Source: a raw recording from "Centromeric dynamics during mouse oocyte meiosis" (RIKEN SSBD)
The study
Confocal time-lapses of mouse oocytes in meiosis, on SUMO, PIAS ligases, Sgo2 and PP2A at centromeres, and on centromeric cohesion.

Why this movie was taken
It is one recording of a set in which oocytes express tagged SUMO1, SUMO2 or SUMO3 in conjugatable (gg) form; here SUMO1, going by the folder name. No treatment is stated. It was not chosen for what it shows and may be uneventful. Left panel: fluorescence, a maximum projection of 10 planes 2.7 µm apart. Green is the tagged SUMO ("NG" in the file name is probably mNeonGreen); magenta is not named and is probably H2B-mCherry (chromosomes). Right panel: transmitted light, middle plane only. Field 30 µm, 0.085 µm per pixel. 61 frames, about 10 min apart, 0 to 601.1 min; 26 are missing and black. The meiotic stage at the start is not recorded. Whole-field jumps are probably the microscope re-centring. Images are smoothed, gamma 0.8, with one fixed contrast per channel, so a weak channel may show mostly background; bleaching is uncorrected. The projection hides depth, so overlap of colours need not mean contact.
Question the movie was meant to answer (inferred): where is tagged SUMO1 in the oocyte, in particular relative to the chromosomes, and does this change over time?

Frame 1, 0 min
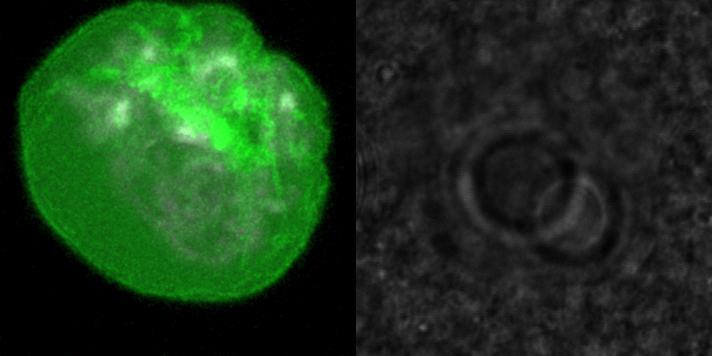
This is a fully grown mouse oocyte, probably still in prophase I arrest, with its large nucleus (the germinal vesicle, GV) intact. Tagged SUMO1 fills a sharply bounded compartment about 26 µm across, the size of a GV, while the surrounding cytoplasm is almost dark. Transmitted light shows two smooth, round, partly overlapping bodies, about 9 and 6 µm wide, probably nucleolus-like bodies. Faint chromatin surrounds this region, with several denser clumps elsewhere, so the chromosomes are not yet condensed into bivalents.

SUMO1 is a small protein that the E1, Ubc9 and ligases such as PIAS attach to target lysines and SENP proteases remove; the gg form can be conjugated. The signal cannot separate free from attached SUMO1. Here it is diffuse in the nucleoplasm and strong over the chromatin clumps, in a compact body beside one clump, and in sheets and streaks on one side. The thin rim fits the nuclear envelope, where SUMO1-modified RanGAP1 sits at pores in other cells. The sheets, next to an indented outline, may be envelope folds.

If meiosis resumes, the envelope should break down, chromosomes condense and a spindle form. The recording can then test whether SUMO1 disperses or stays with chromosomes, centromeres or spindle.

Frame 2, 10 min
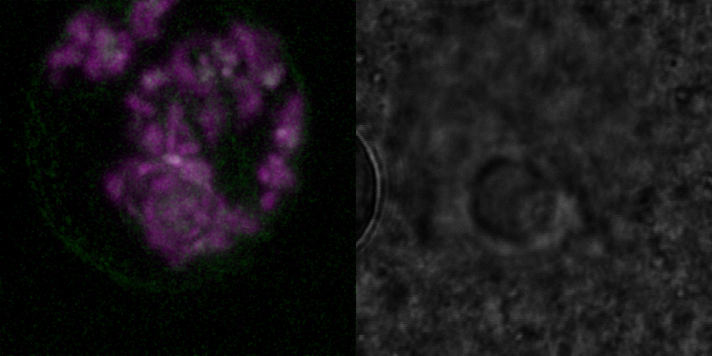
The oocyte has probably resumed meiosis, and its GV envelope has become permeable. Tagged SUMO1 has drained almost completely from the nucleoplasm, leaving weak signal over chromatin and a faint, roughly GV-sized rim. A GV holds only a few percent of a mouse oocyte's volume, so nuclear SUMO1 mixing into the cytoplasm would become very dilute, as the lack of a clear inside-outside difference suggests. The rim may be envelope remnants still carrying SUMO1.

The bright sheets and compact SUMO1 body have also gone. Diffusion alone need not remove bound SUMO1, so these structures probably dissolved or lost SUMO1; a change in imaging settings could add to the drop.

Chromatin now forms separate clumps and a shell near the nucleolus-like body, consistent with early condensation, though losing the SUMO1 haze also unmasks it. A few clumps keep SUMO1 signal; centromeres cannot be identified. The nucleolus-like bodies have weaker edges, as expected if they are disassembling, but a focus shift could contribute.

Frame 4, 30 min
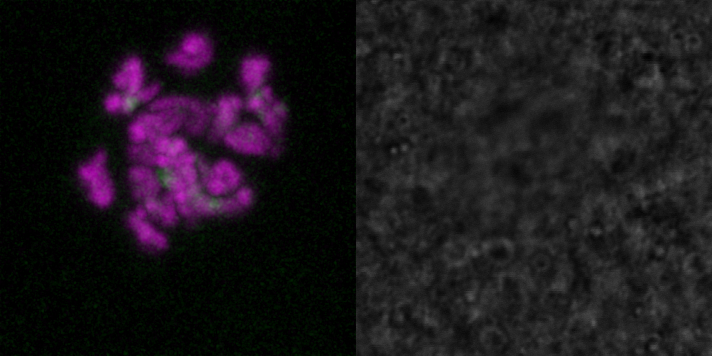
Meiosis resumption has gone further: the envelope is probably fully dismantled and the chromosomes are condensing. The SUMO1-marked rim is gone by 20 min, supporting the view that it was envelope remnant. The nucleolus-like bodies are also no longer visible, as expected if they have dissolved, though transmitted light shows only one plane.

Chromatin that was spread across the GV draws into a cluster about 17 µm wide, mostly by 20 min. In the next 10 min the cluster keeps its size while its clumps become sharper and brighter and some separate, with a few looking like rings or thick rods. This fits condensin-driven compaction into bivalents. In mouse oocytes actin and early microtubules help gather chromosomes, but neither is labelled here.

SUMO1 persists in a few small patches where clumps meet, and most chromatin has little. Mouse centromeres lie near chromosome ends and cluster in chromocentres, so these may be pericentromeric sites, but without a centromere marker that is a guess.

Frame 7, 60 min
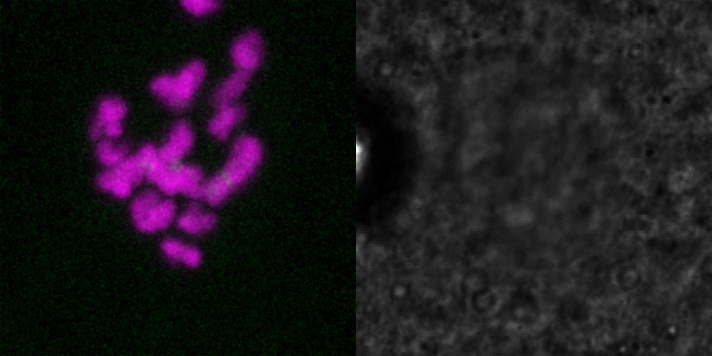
The chromosomes keep condensing and separate into individual bodies, as expected in early prometaphase I. The knotted, uneven chromatin of 30 min becomes smoother rods and compact lobed bodies by 40 min. By 60 min these are thicker and brighter, with clear gaps between many of them. Fewer than the 20 bivalents of a mouse oocyte can be counted, so several must still touch or overlap in projection.

The group also loosens and becomes longer and narrower, with one chromosome reaching the field edge, so it is no longer simply gathering inward. In other mouse oocytes, growing microtubules push chromosomes outward from a central mass; that could explain the spread, but tumbling of the group could also change its outline.

Tagged SUMO1 on chromatin shrinks to a few compact foci rather than vanishing. Two larger patches and several small ones at 40 min become four foci about 1 µm wide at 60 min, two at the central junction and two along one rod. SENP deconjugation or loss of SUMO1-bearing proteins could cause this; they could be pericentromeric, but four foci cannot mark every centromere. A faint SUMO1 haze also fills the space around the chromosomes, stronger than in the cytoplasm farther out, so some SUMO1 stays in the region where the spindle should form.

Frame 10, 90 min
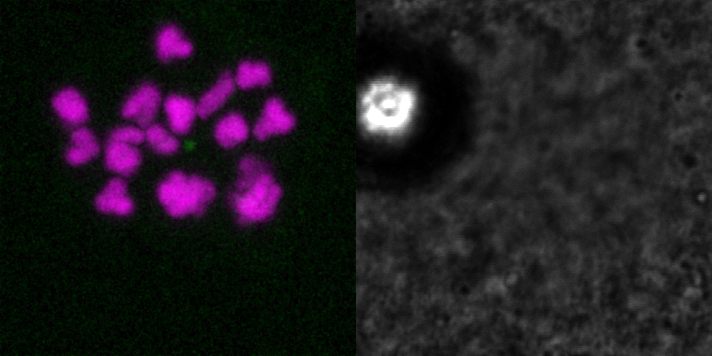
The chromosomes have separated into individual compact bivalents, as expected in prometaphase I. The knot that joined the central chromosomes at 60 min has come apart, and about 15 bodies can be made out, mostly 2.5 to 4 µm long, with several lobed. This is still short of 20, so the larger masses probably hold more than one bivalent. Continued condensation would shorten them, though end-on views also look short.

The group is now rounder, about 20 µm across, with open space among its members. This better supports outward spreading by a growing microtubule ball, known in other mouse oocytes, although tumbling could contribute and microtubules are unlabelled.

Tagged SUMO1 is no longer distinct on chromatin. Instead, one spot about 1 µm wide lies in a gap between chromosomes. It may be an aggregate of SUMO1-bearing proteins or material at a microtubule-organising centre, newly formed or previously hidden by chromatin at the central junction. Its position off the chromosomes argues against a centromere.

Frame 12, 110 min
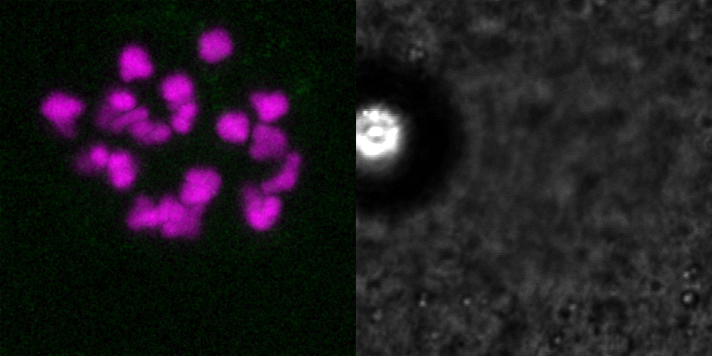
The bivalents have moved outward and rearranged around a more open centre, consistent with continued prometaphase I. About 17 or 18 bodies can now be made out, approaching the expected 20, and the group is slightly wider, about 22 µm across. Several central chromosomes have shifted toward the sides, leaving a chromosome-poor space several micrometres wide. In other mouse oocytes, chromosomes move to the surface of the growing microtubule mass and then form a belt around it. This could be an early stage of that process, but a projection cannot tell a ring from a shell, and the spindle is unlabelled.

The distinct SUMO1 spot seen between chromosomes at 90 min is gone, so it was probably transient, though it could have left the imaged volume. Instead, weak SUMO1 patches line up in a broken arc along one side of the group, partly outside the chromosomes and partly among them. An arc suggests a membrane or sheet rather than chromosomal sites, perhaps material derived from the old nuclear envelope. None marks a consistent place on each bivalent, so there is still no detectable centromeric enrichment.

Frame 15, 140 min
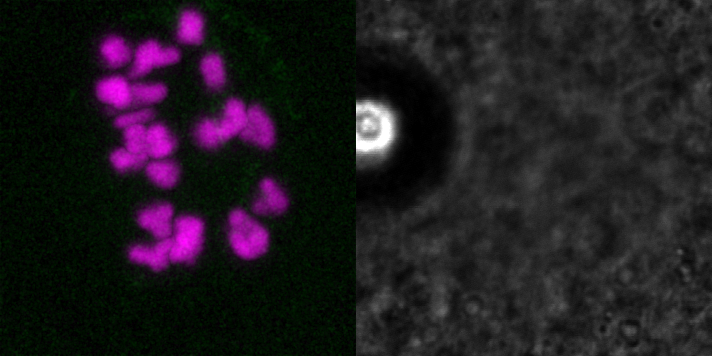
The bivalents are still rearranging in prometaphase I and have not formed a single metaphase plate. The group has changed from about 22 by 18 µm to about 22 by 16 µm, now with its long axis turned roughly a quarter turn. About half the chromosomes form a loose column on one side, facing a sparser set across a chromosome-poor space. A belt around the microtubule mass, seen obliquely, would look like this, but so might a tilted or rotated group. About 19 bodies can be made out, close to the expected 20. Two rods lie across the column, perhaps along a developing spindle axis, though most bivalents share no clear orientation, and the 30 min gap prevents following individuals.

Tagged SUMO1 now forms two curved strands on one side of the group, each about 10 to 12 µm long and roughly 5 µm apart. The outer one lies beyond the chromosomes and the inner one runs among them. They look like the edges of a thin sheet, so nuclear-envelope remnant or pore-bearing membrane is likely: in HeLa cells SUMO1-modified RanGAP1 sits at pores of both the envelope and annulate lamellae (PMC4671610). In sister oocytes of this set, the rim around the chromosomes breaks into similar sheets. Membrane is unlabelled here. Bivalents show no consistent SUMO1 site.

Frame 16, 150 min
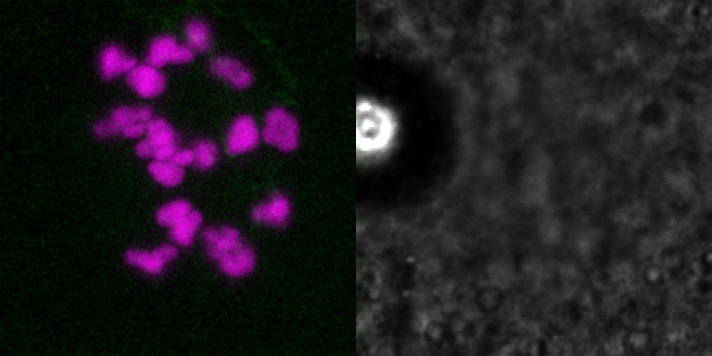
The bivalents keep shifting relative to one another in prometaphase I, still without a metaphase plate. The group is about 22 µm long and slightly wider, about 17 to 18 µm, but its members regroup rather than turning as one body. The long column opens into separate clusters, while two of three touching bivalents opposite it now have a clear gap between them. A chain of bivalents reaches from the column into the formerly chromosome-poor space. This weakens the reading of 140 min as an obliquely viewed belt, although in projection these bivalents could lie above or below an open centre.

Shifts of about 1 to 3 µm in 10 min, in different directions, suggest bivalents moving individually along microtubules. In other mouse oocytes, early kinetochore attachments are often unstable and corrected repeatedly, which could underlie this.

The two curved SUMO1 strands persist on the same side with nearly the same course while the bivalents move, so they are a stable structure separate from the chromosomes. The inner strand crosses a few bivalents in projection, without marking a consistent site on them.

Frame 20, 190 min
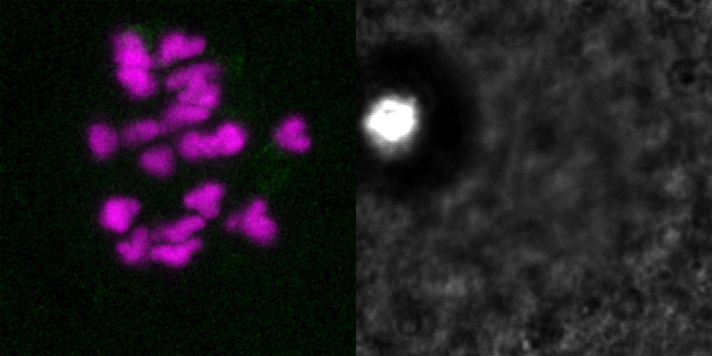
The bivalents are beginning to share an orientation, which suggests that the spindle is becoming bipolar during prometaphase I. At 150 and 160 min their long axes pointed in many directions. By 190 min about six or seven elongated bivalents lie roughly parallel and across the long axis of the group, as expected if homologous kinetochores are being pulled toward opposite poles. This gives some support to the spindle axis guessed at 140 min, but tension and attachments are not visible. Congression is incomplete: a heart-shaped bivalent lies well to one side, some near the end of the group do not share the orientation, and a gap divides the group. About 18 bodies can be made out, so some overlap.

The SUMO1 sheet is collapsing. Both strands are still clear at 160 min, but by 190 min they have shortened into thicker clumps, the largest about 3 µm long at the end of the group and another beside the outlying bivalent, joined by weaker signal. Spindle microtubules may be gathering membrane-bound material, though neither is labelled. No consistent SUMO1 focus appears on the bivalents, including at their ends.

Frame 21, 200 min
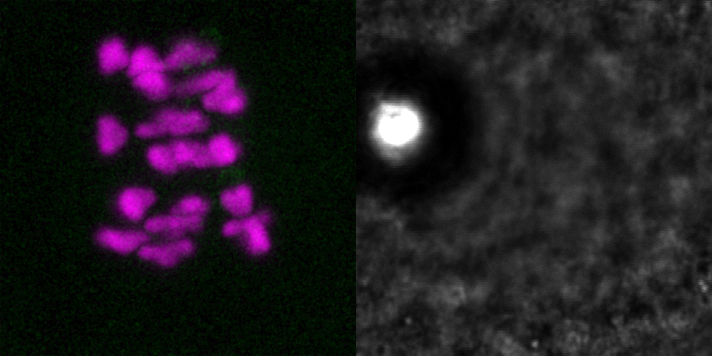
The bivalents are becoming better organised across a shared axis, so late prometaphase I congression is probably advancing on a bipolar spindle. The group narrows from about 19 to 15 µm across while its length stays near 20 µm, and more elongated bivalents now lie parallel across it. This strengthens the reading at 190 min: opposite poles probably pull homologous kinetochores along this short axis.

The heart-shaped bivalent no longer lies far to one side. It may be the body now beside the lower cluster, a move of about 7 µm, but 10 min gaps do not prove identity. Two or three bodies stay outside the main column and a gap still divides the group, so no compact plate has formed. About 17 bodies can be made out.

The SUMO1 clumps have moved inward with the bivalents. They still form a row along the same side, from the end of the group, over and between the upper bivalents, to a patch about 2 µm wide in the gap. This fits the collapsing sheet being drawn into the spindle region. None consistently marks bivalent ends or centres.

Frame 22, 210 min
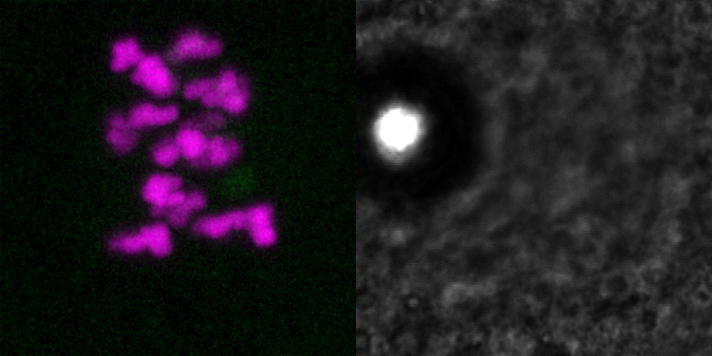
The bivalents keep shifting individually in prometaphase I, and congression makes no clear net progress. The group stays about 19 by 15 µm, so its narrowing at 200 min has paused. Several elongated bivalents still lie across it, which fits the inferred bipolar spindle, but their parallel order is looser. The body that stood apart at one side now adjoins an elongated neighbour, and the lower bivalents have regrouped into tighter clusters with gaps between them. Continued attachment and release of kinetochores probably drives this, although tilting could contribute. Only about 14 or 15 bodies can be separated because more of them overlap.

The brightest SUMO1 patch, about 2 to 2.5 µm across, sits in the chromosome-free gap where a smaller one lay at 200 min, so it probably grew by gathering material. Weaker patches still overlie several upper bivalents in the same row. They are too few and too irregular to be centromeres, and fit remnants of the collapsing sheet lying above, below or between the chromosomes.

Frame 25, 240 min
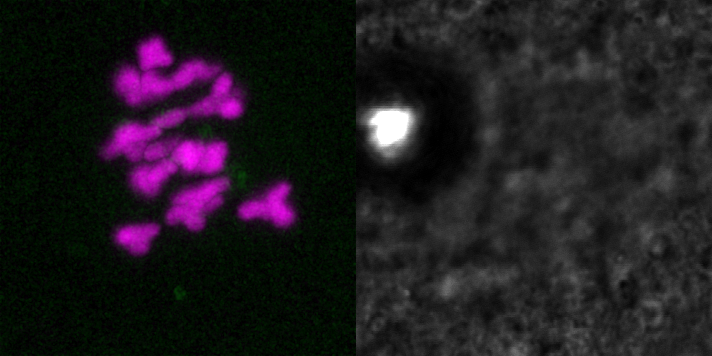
Congression has probably resumed as the bipolar spindle strengthens, though the oocyte is still in prometaphase I. Most bivalents now lie in nearly parallel, slightly tilted rows across a main column about 12 µm wide, much more orderly than at 210 min. Several are drawn out, and some line up nearly end to end, as expected if homologous kinetochores pull toward opposite poles while chiasmata and cohesin hold them together. Tension itself is not visible, and overlap in projection could make the rows look continuous. A Y-shaped body, perhaps the one at the edge of the group at 210 min, lies clear of the column and another is isolated at its end, so there is no complete plate.

The SUMO1 sheet has now broken into separate compact pieces. About five small patches, each about 1 µm wide, lie over and between the upper rows, the gap patch has become smaller and rounder, and a spot about 1 µm wide sits roughly 5 µm beyond the column's end, off the inferred pole axis. Scattered positions like these argue against spindle poles or centromeres and fit fragments of envelope-derived or annulate membrane rounding up, although no membrane marker is present.

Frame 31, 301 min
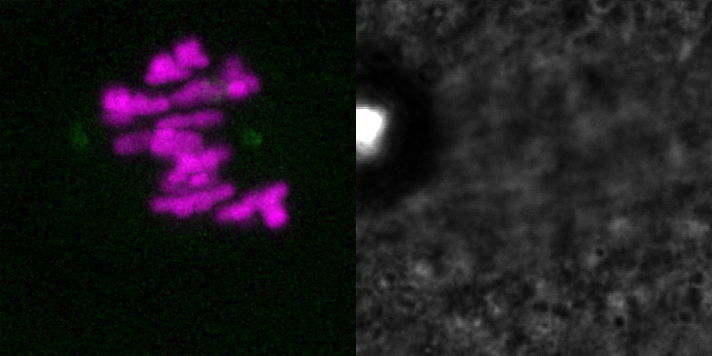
The spindle is probably now clearly bipolar, and the bivalents are lining up on it in late prometaphase I. The column shortens from about 18 to 16 µm, and most bivalents become slender rods lying nearly parallel across it. This fits homologous kinetochores being pulled apart while chiasmata and cohesin hold them together. The isolated body at the column's end reaches its neighbour by 250 min and no longer stands apart. The Y-shaped outlier, still separate at 250 min, now nearly touches the column. Bivalents remain staggered along the pole axis, so there is no tight metaphase plate.

Tagged SUMO1 has gathered into fewer, rounder bodies. At 250 min the brightest, about 2 µm wide, overlies a bivalent; by 301 min there are three, each about 1.5 to 2 µm, and the one over an upper bivalent looks hollow. Two lie on opposite sides of the column, 14 to 15 µm apart, where SUMO1 at spindle poles would be expected, but the third fits no pole. In sister oocytes of this set, several similar bodies form all around the chromosomes from collapsing sheets. Rounded membrane or pore remnants are therefore more likely than poles. None consistently marks centromeres.

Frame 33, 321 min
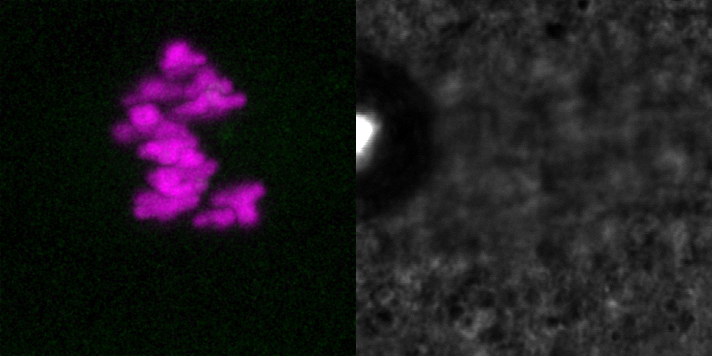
The oocyte remains in late prometaphase I, with its bivalents still being repositioned and no tight metaphase plate. At 311 min a rod reaches several micrometres from the column toward one inferred pole; by 321 min nothing projects that far, suggesting it was pulled back or reoriented. The Y-shaped outlier and its rod-like neighbour stay beside the column's end, now across a clear gap. The column remains about 16 µm long, but its bivalents look shorter, thicker and more overlapped, as tilt of the spindle in depth or lower tension would produce.

The three SUMO1 bodies are shrinking and moving inward. At 311 min the two flanking ones are smaller and about 12 µm apart instead of 14 to 15. By 321 min the body over the upper bivalents is the brightest and looks ring-like, a weak one lies beside the column, and two fainter patches overlie chromosomes lower down. Flanking bodies that drift in and fade are hard to reconcile with stable poles, and support remnants being dispersed or carried along the spindle. Their scattered positions show no general centromeric enrichment.

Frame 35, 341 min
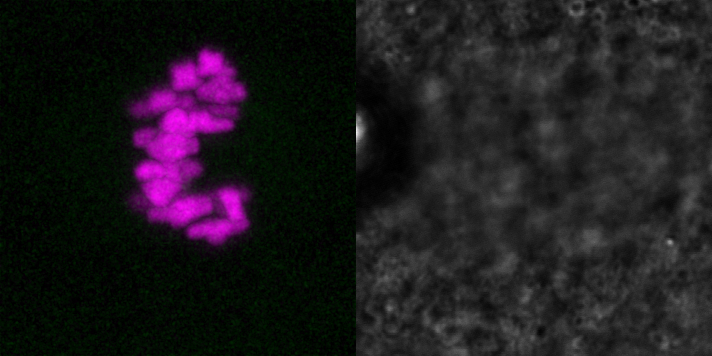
The bivalents move closer to a metaphase alignment, although congression is still incomplete. The group narrows from about 13 to 10 µm along the inferred pole axis while lengthening slightly to about 16.5 µm. Two rods protruding toward one inferred pole at 331 min no longer reach as far out by 341 min, and the two outliers move in against the column's end. This fits motors and changing kinetochore attachments drawing bivalents toward the equator, although tilt could contribute. One outlier now looks like a rod lying nearly along the column, across the inferred axis, so it probably lacks proper attachment to both poles.

In transmitted light, a granule-poor zone extends beyond the chromosomes on both sides, as expected where a spindle excludes organelles, though only one plane is seen. Tagged SUMO1 forms a faint, even haze over much the same oval, brighter than the granular cytoplasm around it. SUMO1 is known on the spindle of other dividing cells (PMC4616058), but a soluble pool with more room between excluded organelles would look the same.

The compact SUMO1 bodies are nearly gone: a short streak and weak patches remain at 331 min, and one faint patch over the column at 341 min. None was a stable centromeric mark.

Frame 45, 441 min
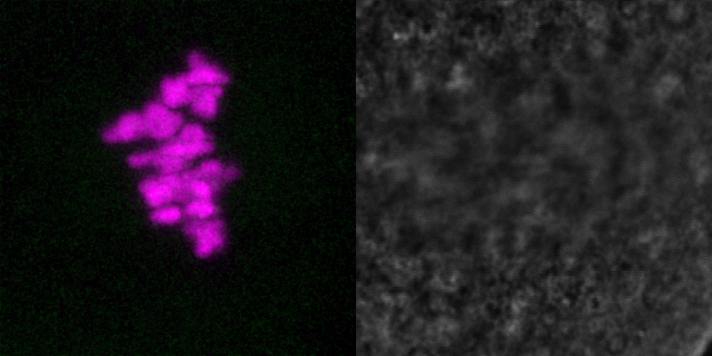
The oocyte stays in late prometaphase I: its bivalents keep being repositioned, but neither a tight plate nor anaphase appears. The rod lying along the column at 341 min is no longer seen by 361 min, and bivalents there lie across the column, so a poorly attached one probably reoriented toward both poles. Others still make excursions. One body juts toward an inferred pole only at 361 min, and a round body beside the column at 391 min touches it by 411 min. By 441 min the concave side has filled in, but the column remains staggered, about 17.5 by 11.5 µm, so the 341 min narrowing did not last. Persistent misalignment could keep the spindle checkpoint active, though that is a guess.

The granule-poor zone persists on both sides, as expected around a spindle. A possible oocyte edge enters the field at 441 min, which could reflect spindle migration or re-centring.

The last compact SUMO1 body, about 1 µm wide, appears beside the upper end of the column at 351 min and is gone by 361 min. No distinct foci follow, on bivalents or at inferred poles. The diffuse SUMO1 haze remains, filling an oval about 20 by 15 µm that matches the granule-poor zone, so a weak pool stays in the spindle region.

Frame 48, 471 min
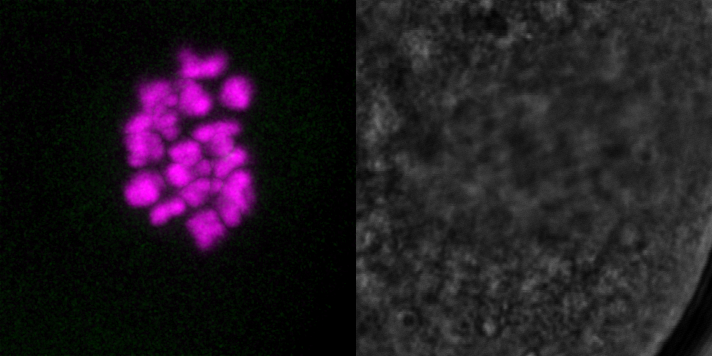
The spindle has probably turned relative to the view, so the bivalents are now seen partly end-on; the oocyte is still in late prometaphase or early metaphase I. At 461 min most are still rods stretched across the column, some projecting toward each inferred pole. Ten minutes later many look short and round, with open gaps between them, yet the group remains about 17 by 11 µm. Spindle tilt explains why so many bivalents change shape together. Loss of tension is an alternative, while early anaphase is less likely: about 17 bodies can be made out, with several in the middle rather than two separating sets.

The edge suspected at 441 min is now clearly the oocyte's margin, and the centre of the chromosome group lies roughly 16 µm from it instead of about 21 µm. This favours spindle migration toward the cortex, which uses actin in other mouse oocytes, although rolling of the oocyte could contribute.

The SUMO1 haze still surrounds the chromosomes and looks rounder at 471 min, as it would if a spindle were seen more end-on. A new SUMO1 focus about 1.2 µm wide overlies bivalents on one side of the group. A single focus cannot represent centromeres generally; it may be another remnant or a local assembly. The other bivalents show none.

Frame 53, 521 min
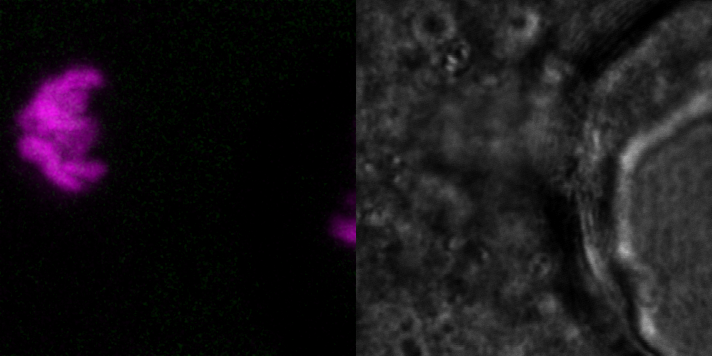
The oocyte has gone through anaphase I and is extruding, or has just extruded, its first polar body. The bivalents have been replaced by a compact crescent about 11 by 7 µm, with a second chromatin mass, cut off by the field edge, at least 23 µm away beyond a deep cleft at the oocyte margin. The crescent's projecting ends face the cleft, as expected when centromeres lead toward the retained pole and chromosome arms trail. A granule-poor zone between crescent and cleft is probably the spindle midzone, narrowing toward a likely midbody.

In other mouse oocytes, APC/C frees separase to cleave arm cohesin, while Sgo2-PP2A protects centromeric cohesin, keeping sister chromatids paired. The missing frames hide the onset, so the checkpoint was satisfied before 521 min despite the staggered alignment. The cleft supports the earlier reading of spindle migration.

Tagged SUMO1 is now clearly enriched over the retained chromosomes, in two broad patches, while the surrounding cytoplasm and midzone are dark. The enrichment is several times stronger than over equally bright chromatin at 461 to 471 min, so bleed-through is an unlikely cause. The drop in CDK1 activity at anaphase may let SUMO1 conjugation, or SUMO1-bearing proteins, return to chromatin. The patches are too broad to assign to centromeres.

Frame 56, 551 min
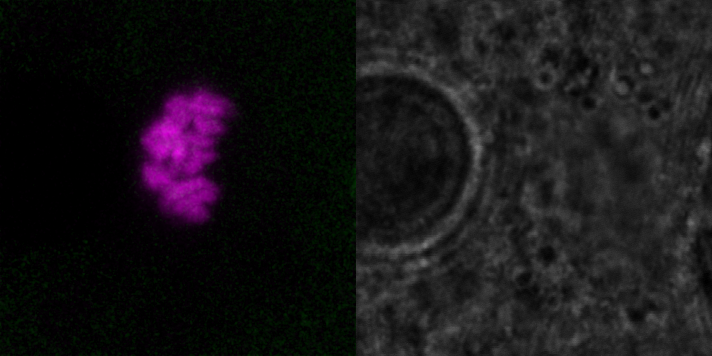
The oocyte has probably left anaphase I and is entering meiosis II with its chromosomes still condensed, since no nucleus re-forms. The retained crescent loosens into a fuller mass about 12 by 8 µm, with gaps between thick lobes where it was nearly solid at 521 min. Several lobes still point toward the oocyte margin on the cleft side, about 13 µm away. In other mouse oocytes, CDK1 activity rises again after polar body extrusion and a second spindle assembles around sister-chromatid pairs. Looser packing fits that stage, though no metaphase II plate is clear and tilt could contribute. The polar body chromatin is out of view after re-centring.

A smooth round body at least 15 µm wide lies against the chromosomes' other side, probably a vacuole. It could have been just outside the field at 521 min, so when it formed is unknown.

Tagged SUMO1 remains enriched over the retained chromosomes in two or three patches, weaker than at 521 min. Their fading alongside loosening chromatin suggests a transient association around the exit from meiosis I. The vacuole-like body is darker than its surroundings, so the cytoplasm probably holds a weak, dispersed SUMO1 pool, or autofluorescence. No consistent centromeric site can be assigned.

